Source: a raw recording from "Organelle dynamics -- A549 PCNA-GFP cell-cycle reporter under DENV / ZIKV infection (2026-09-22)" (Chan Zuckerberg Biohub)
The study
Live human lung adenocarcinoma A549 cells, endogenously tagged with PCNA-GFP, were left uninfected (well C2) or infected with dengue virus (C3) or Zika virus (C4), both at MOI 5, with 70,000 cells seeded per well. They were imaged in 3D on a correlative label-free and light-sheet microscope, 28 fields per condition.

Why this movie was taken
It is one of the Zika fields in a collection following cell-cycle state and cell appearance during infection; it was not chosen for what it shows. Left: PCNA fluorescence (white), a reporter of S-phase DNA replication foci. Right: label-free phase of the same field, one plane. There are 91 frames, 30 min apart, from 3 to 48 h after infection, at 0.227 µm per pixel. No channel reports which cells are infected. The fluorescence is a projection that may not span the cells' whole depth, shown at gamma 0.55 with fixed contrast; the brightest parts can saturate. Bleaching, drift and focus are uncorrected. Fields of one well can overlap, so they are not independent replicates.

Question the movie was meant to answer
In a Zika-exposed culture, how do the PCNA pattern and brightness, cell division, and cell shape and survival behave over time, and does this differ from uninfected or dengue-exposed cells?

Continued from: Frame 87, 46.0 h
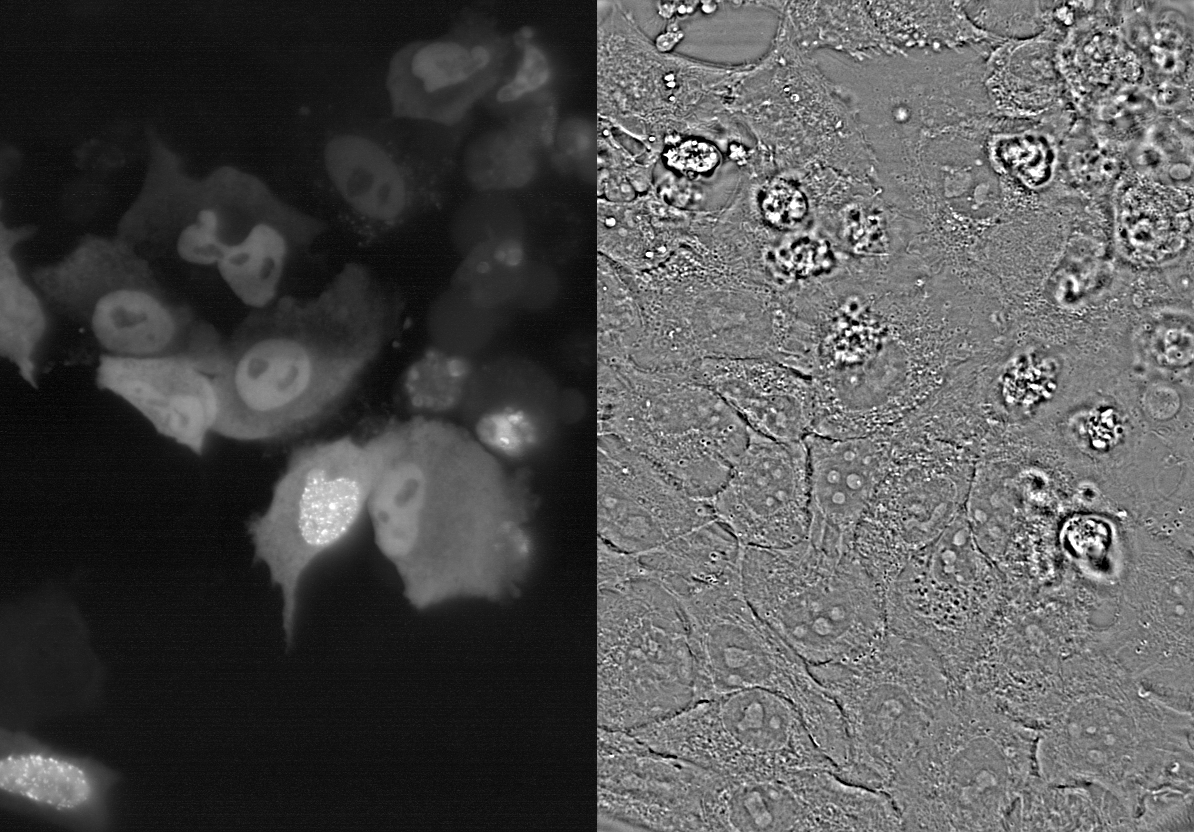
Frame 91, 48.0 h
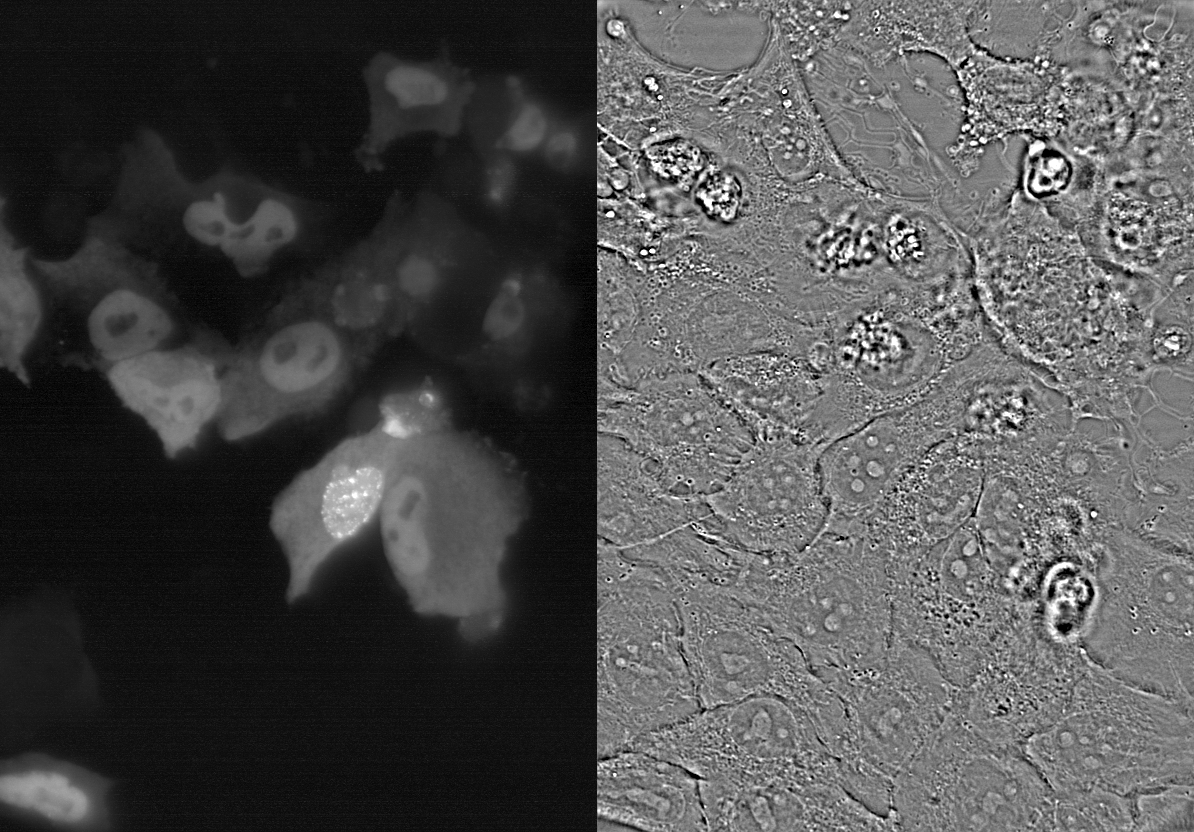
Another cell on the damaged side dies abruptly, although it looked intact at 46.5 h; it is the surviving member of the early pair I first called binucleate. By 47 h its thin, widely spread sheet pulls in on radiating retraction fibres. Its nucleus shrinks and loses its nucleolar gaps, becoming a small, smooth ball by 47.5 h. That persistent nuclear ball argues against mitotic rounding. By 48 h the cell is a flattened, granular mass with fading PCNA, resembling the earlier lytic-looking death; membrane rupture is likely, Zika's role unproven.

The edge nucleus thins to fewer foci by 47.5 h and turns nearly smooth at 48 h, so this cell is probably finishing an S phase of about 25 h. The central nucleus, about 20 h after onset, now has somewhat fewer, larger foci, suggesting very slow progress rather than complete arrest.

The two nuclei sharing one cell now press together into a continuous-looking U, whether fused, bridged or only overlapping. A drifting corpse settles against the central pair, with no clear engulfment. No mitosis appears.

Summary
A549 cells in this field run an unsynchronised cycle, which PCNA reports as the clamp loads into S-phase foci, unloads in G2 and floods the cell when the nuclear envelope opens. Until about 30 h the cycle runs freely. Three S phases followed from first to last foci take about 13, 15.5 and 14 h, G2 takes about 1–3 h, and daughters rebuild nuclei within an hour or two. Of two sisters born near 5 h, one enters S after about 8 h and the other after nearly 23 h. Some divisions go wrong, leaving a pair of touching nuclei, a nucleus-free fragment, a three-nucleus group and a cell pair with uneven nuclear masses.

Death becomes visible from 24.5 h and spreads from 27 h. Some cells bleb into refractile balls, as in apoptosis, while others balloon and lose PCNA, as in lysis. Cytoplasmic vacuoles appear near 31 h beside indented nuclei, and that side collapses from 36.5 h. The last clear division ends near 30.5 h. Late survivors migrate into gaps, and two nuclei keep S-phase foci for about 20 h or more. This order fits advancing Zika infection, which rounds other A549 cultures from about 24 h (PMC9431523), but does not prove it.

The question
The movie answers partly for this culture; it carries no infection marker, and any comparison rests on a few fields. PCNA foci form and clear normally early on (3 and 13 h), but fewer nuclei carry them late (34.5 and 48 h). Foci-bearing nuclei are usually the brightest. I read no brightness trend, since bleaching, focus and cell thickness are uncorrected. Division is frequent to 30.5 h (13 and 23 h show recent or ongoing divisions), then not clearly seen. Vacuoles, deformed nuclei and corpses mark 34.5 h, and dying cells and remnants 48 h. In two uninfected fields the sheet stays covered without accumulating corpses, cells still divide after 40 h (one near 46.5 h), and four followed S phases last 12.5–18 h. A dengue field also fills with corpses from the mid-30s. Since uninfected cells had the same imaging schedule, light alone probably does not explain the deaths, but one well per condition leaves local crowding and well effects open. Uninfected cells also hold clusters of round dark vesicles without dying.

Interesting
1. Late S phase may be slowed. The central nucleus entered S at about 28 h and still has foci at 48 h, and an edge nucleus kept them from about 22.5 to 47.5 h, both longer than the 13–15.5 h seen earlier here and the 12.5–18 h in uninfected cells. Stalled forks or nucleotide shortage could explain this. I am confident that foci persist, but two cells are few and the cause is open. EdU pulses and DNA-fibre assays, with mock and low-light controls, would test it.

2. Vacuolated cells die together on one side of the sheet, where indented nuclei came first. Virus-remodelled ER could deform nuclei and then swell, with damage spreading locally. The association is moderately sure and Zika's role is not. ER and viral NS3 labels, plus caspase and membrane-permeability dyes, would show whether infection precedes vacuoles and separate the death routes.

3. A probable micronucleus carried foci and lost them with its main nucleus near 27.5 h, suggesting shared S-phase control and at least some working import. This is one case, moderately sure. Lamin, import-reporter and EdU imaging would test it, and micronucleus counts against mock would show any Zika link.

